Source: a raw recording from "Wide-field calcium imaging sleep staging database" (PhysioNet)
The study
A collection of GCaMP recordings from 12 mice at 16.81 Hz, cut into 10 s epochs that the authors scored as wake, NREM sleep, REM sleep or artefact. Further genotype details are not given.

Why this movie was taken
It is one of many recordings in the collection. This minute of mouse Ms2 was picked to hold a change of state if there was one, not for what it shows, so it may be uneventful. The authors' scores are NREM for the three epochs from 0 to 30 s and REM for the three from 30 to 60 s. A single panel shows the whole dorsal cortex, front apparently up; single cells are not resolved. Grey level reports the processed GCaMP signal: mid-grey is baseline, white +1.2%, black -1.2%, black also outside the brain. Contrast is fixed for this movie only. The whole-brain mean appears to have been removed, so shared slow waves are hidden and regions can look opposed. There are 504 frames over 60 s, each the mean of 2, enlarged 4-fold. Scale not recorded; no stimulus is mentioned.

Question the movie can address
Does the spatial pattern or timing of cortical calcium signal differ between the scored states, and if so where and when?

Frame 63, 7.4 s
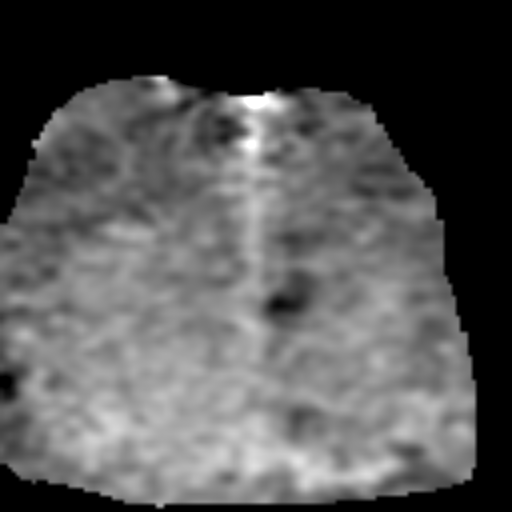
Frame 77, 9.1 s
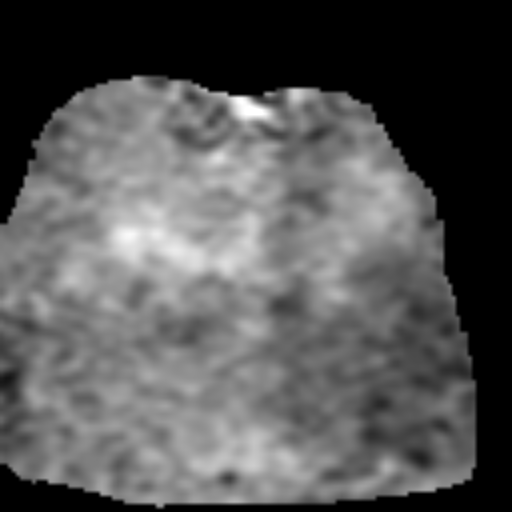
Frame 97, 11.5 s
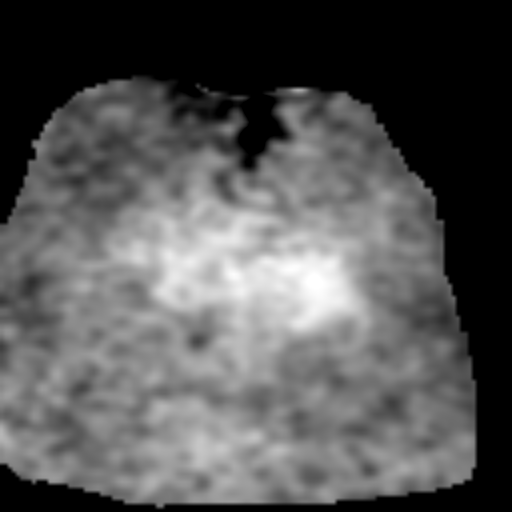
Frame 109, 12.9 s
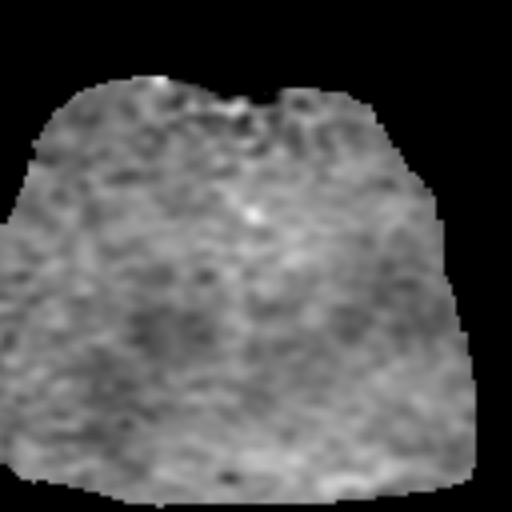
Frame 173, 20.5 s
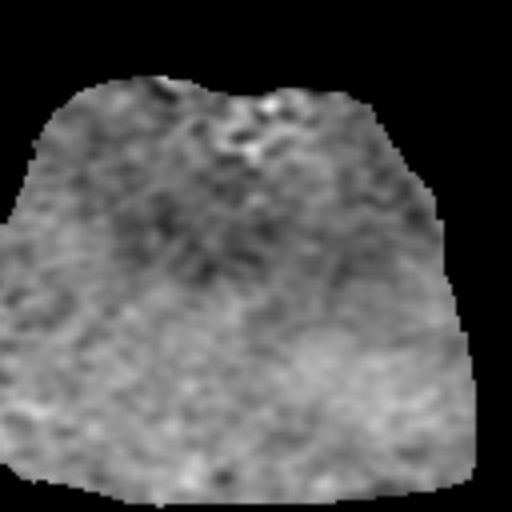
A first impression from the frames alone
The midline flips sign along its length, and may reveal the cortex-wide wave removed by processing. Seen: a narrow midline line is bright at 7.4 s, with a bright posterior rim. At 18.7 s a broader dark stripe runs nearly the whole midline while the hemispheres beside it are mildly and evenly bright and parts of the rim are dark; a fainter stripe is present at 25.5-25.6 s. The 18.7 s stripe is not discussed in the notes. Established: subtracting the mean gives weakly responding pixels the inverted global signal. Inference: the sinus and rim could act as an accidental reference, with dark marking a hidden global up state and bright a global down state. The different widths also allow blood volume or movement to contribute.

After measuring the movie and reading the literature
Midline stripe is probably vascular or motion artefact
A thin stripe along the middle of the sleeping mouse's brain image really does turn bright and dark for seconds at a time, but the brain's edge does not reliably follow it as a readout of a hidden brain-wide wave should, and an awake mouse shows the stripe too, so blood-vessel or movement signal is likelier, though neither could be measured here.

The cause of the stripe cannot be tested directly: the removed brain mean, haemoglobin reflectance, EEG and displacement are absent. What follows separates what is seen from what is inferred.

The midline of the dorsal cortex lies under the superior sagittal sinus (established knowledge). The reader proposed that this line and the brain's rim, being weakly responsive, show an inverted copy of the cortex-wide wave removed by processing.

The line is seen. Relative to flanking tissue it is about 50 grey levels up at 7.4 s, 27 down around 18.7 s and 25 down around 25.5 s, and varies more than all 14 control columns. Nearly every block along it has the same sign at each of these three times, so it flips in time, not along its length. Excess narrow-midline fluctuation is present in 6 of 6 movies from four mice, including one awake mouse, so it is not confined to NREM.

The rim does not behave as one reference. At 7.4 s only the right posterior strip is bright; at 18.7 s the right rim is slightly bright while the rest is dark.

The proposed effect could exist. Injecting a hidden wave with weak midline and rim gain and then subtracting the mean produced strong midline-rim agreement; regressing the mean left nothing to recover. In the real movies, 5 of 6 show positive delta-band agreement above a surrogate null, which favours the reader. But both contrasts subtract nearby hemisphere, so hemispheric activity alone can produce it. After removing five hemispheric components, 2 of 6 remain positive above null, at 0.25 and 0.14, and both fall to 0.10 with ten. An injected 10-grey wave survives that step in all five sleep movies, though not in the awake one. Against my reading, slow agreement in Ms4 and Ms8 remains above null, and delta-band midline variability is lower in REM in three of four movies, clearly only in Ms4. Shared vascular or movement signal could also produce the slow agreement.

I therefore infer residual vascular absorption or pressure/axial movement over the sinus, about 65% likely. Most power is below 0.5 Hz and the largest episode lasts 3.6 s, but the line also exceeds control columns at faster rates, and most episodes are shorter. The nearly symmetric profile disfavours sideways shift. In Ms2, medial cortical activity adds to the line. Mean removal may shape its sign and size; four-fold enlargement, two-frame averaging and one-minute excerpts would not create a line fixed to the midline.

The nearest opened paper, PMC12119086, suspects the sinus of occluding fluorescence. PMC5648115, from the same university, used regression; its use here is inference. The sleep-staging paper was not found. What remains is a caution about reading this line as cortical activity or as a global reference.

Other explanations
1) Hidden-global-wave reference as main source (about 20%). Needs simple subtraction, not per-pixel regression.
Control: an injected 0.3-2 Hz wave of 10 or 30 grey with weak gain at midline and rim gave delta midline-rim r 0.46-0.73 and 0.87-0.94 after subtraction; after regression r(midline, g) was about 0.
FOR: real delta r 0.35, 0.05, 0.41, 0.56, 0.39, 0.26 (main, fc7, fc1, Ms4, Ms8, Ms11); 5 of 6 exceed their null (0.10-0.14). In Ms8 all rim parts do. In Ms4 and Ms8 slow r rises to 0.46 and 0.60 after removing 5 hemispheric components, above null 0.31 and 0.44. Ms8 and Ms11 have zero-lag edge correlations above null.
AGAINST: after removing 5 hemispheric components delta r is 0.25, -0.10, 0.05, 0.14, -0.02, -0.20: positive above null in 2 of 6 (main, Ms4), falling to 0.10 and 0.10 with 10 components; main posterior and left rim are then -0.02 and -0.06. An injected 10-grey wave survives the same removal in 5 of 5 sleep movies (0.38-0.61), so the step does not simply erase such a signal. It is not informative in Ms11 (0.19), and a 5-grey wave is only partly kept (0.13-0.42). Raw midline and rim oppose in Ms2 delta (about -0.5 in main). The rim is mixed at the named frames. Shared vascular or motion signal would also give positive r.
2) True medial cortex (about 10% as main source): in Ms2 delta seed maps spread over medial cortex; hemispheric components explain 29-78% of narrow delta variance. Does not explain the 8-px line.
3) Sideways image shift (about 3%): profile nearly symmetric (antisymmetric/symmetric 0.02-0.11).
4) Display or codec (about 2%): little saturation, anatomical position in 4 of 4 mice.

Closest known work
Nearest: PMC12119086 (opened at keyword passages). Vessel diameter inversely tracks apparent fluorescence in GFP controls; it suspects a strong sagittal-sinus contribution near midline. Same proposed cause; differs in being two-photon work with no sleep states or mean removal in the passages read. What is left here is only a count: the line is visible in 6 of 6 processed movies of this dataset.
PMC5648115 (opened at keyword passages): per-pixel global regression in GCaMP imaging; the passages read do not use the sinus as a reference.
PMC7758068 (opened by keyword; abstract): large blood-volume changes in NREM and REM; the keyword search gave no passage on sinus or midline.

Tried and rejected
- Lags of +/-5 s in main: posterior edge contrast -0.39 at -0.1 s, left +0.23 at 1.9 s, right +0.28 at -1.5 s: no common sign or lag.
- Uncorrected broadband exceptions to the null that go against my reading: main pooled edge 0.20 (null 0.18), Ms4 left 0.39 (0.34), Ms8 posterior 0.54, right 0.45, pooled 0.39, Ms11 0.44-0.48 in every part. Ms8 and Ms11 do agree in sign across rim parts.
- After 5-component removal, some correlations are significantly negative (fc7 delta -0.10, Ms11 delta -0.20, fc1 right slow -0.60), so the residual may itself be distorted.
- NREM versus REM narrow delta SD by half: main 4.8/4.4, fc7 4.2/3.7, Ms4 5.5/3.7, Ms8 3.3/3.3. Three of four are lower in REM, the direction a hidden slow wave predicts; only Ms4 clearly. One 30 s block per state, no significance test.
- Displacement and haemoglobin could not be measured from these processed movies.

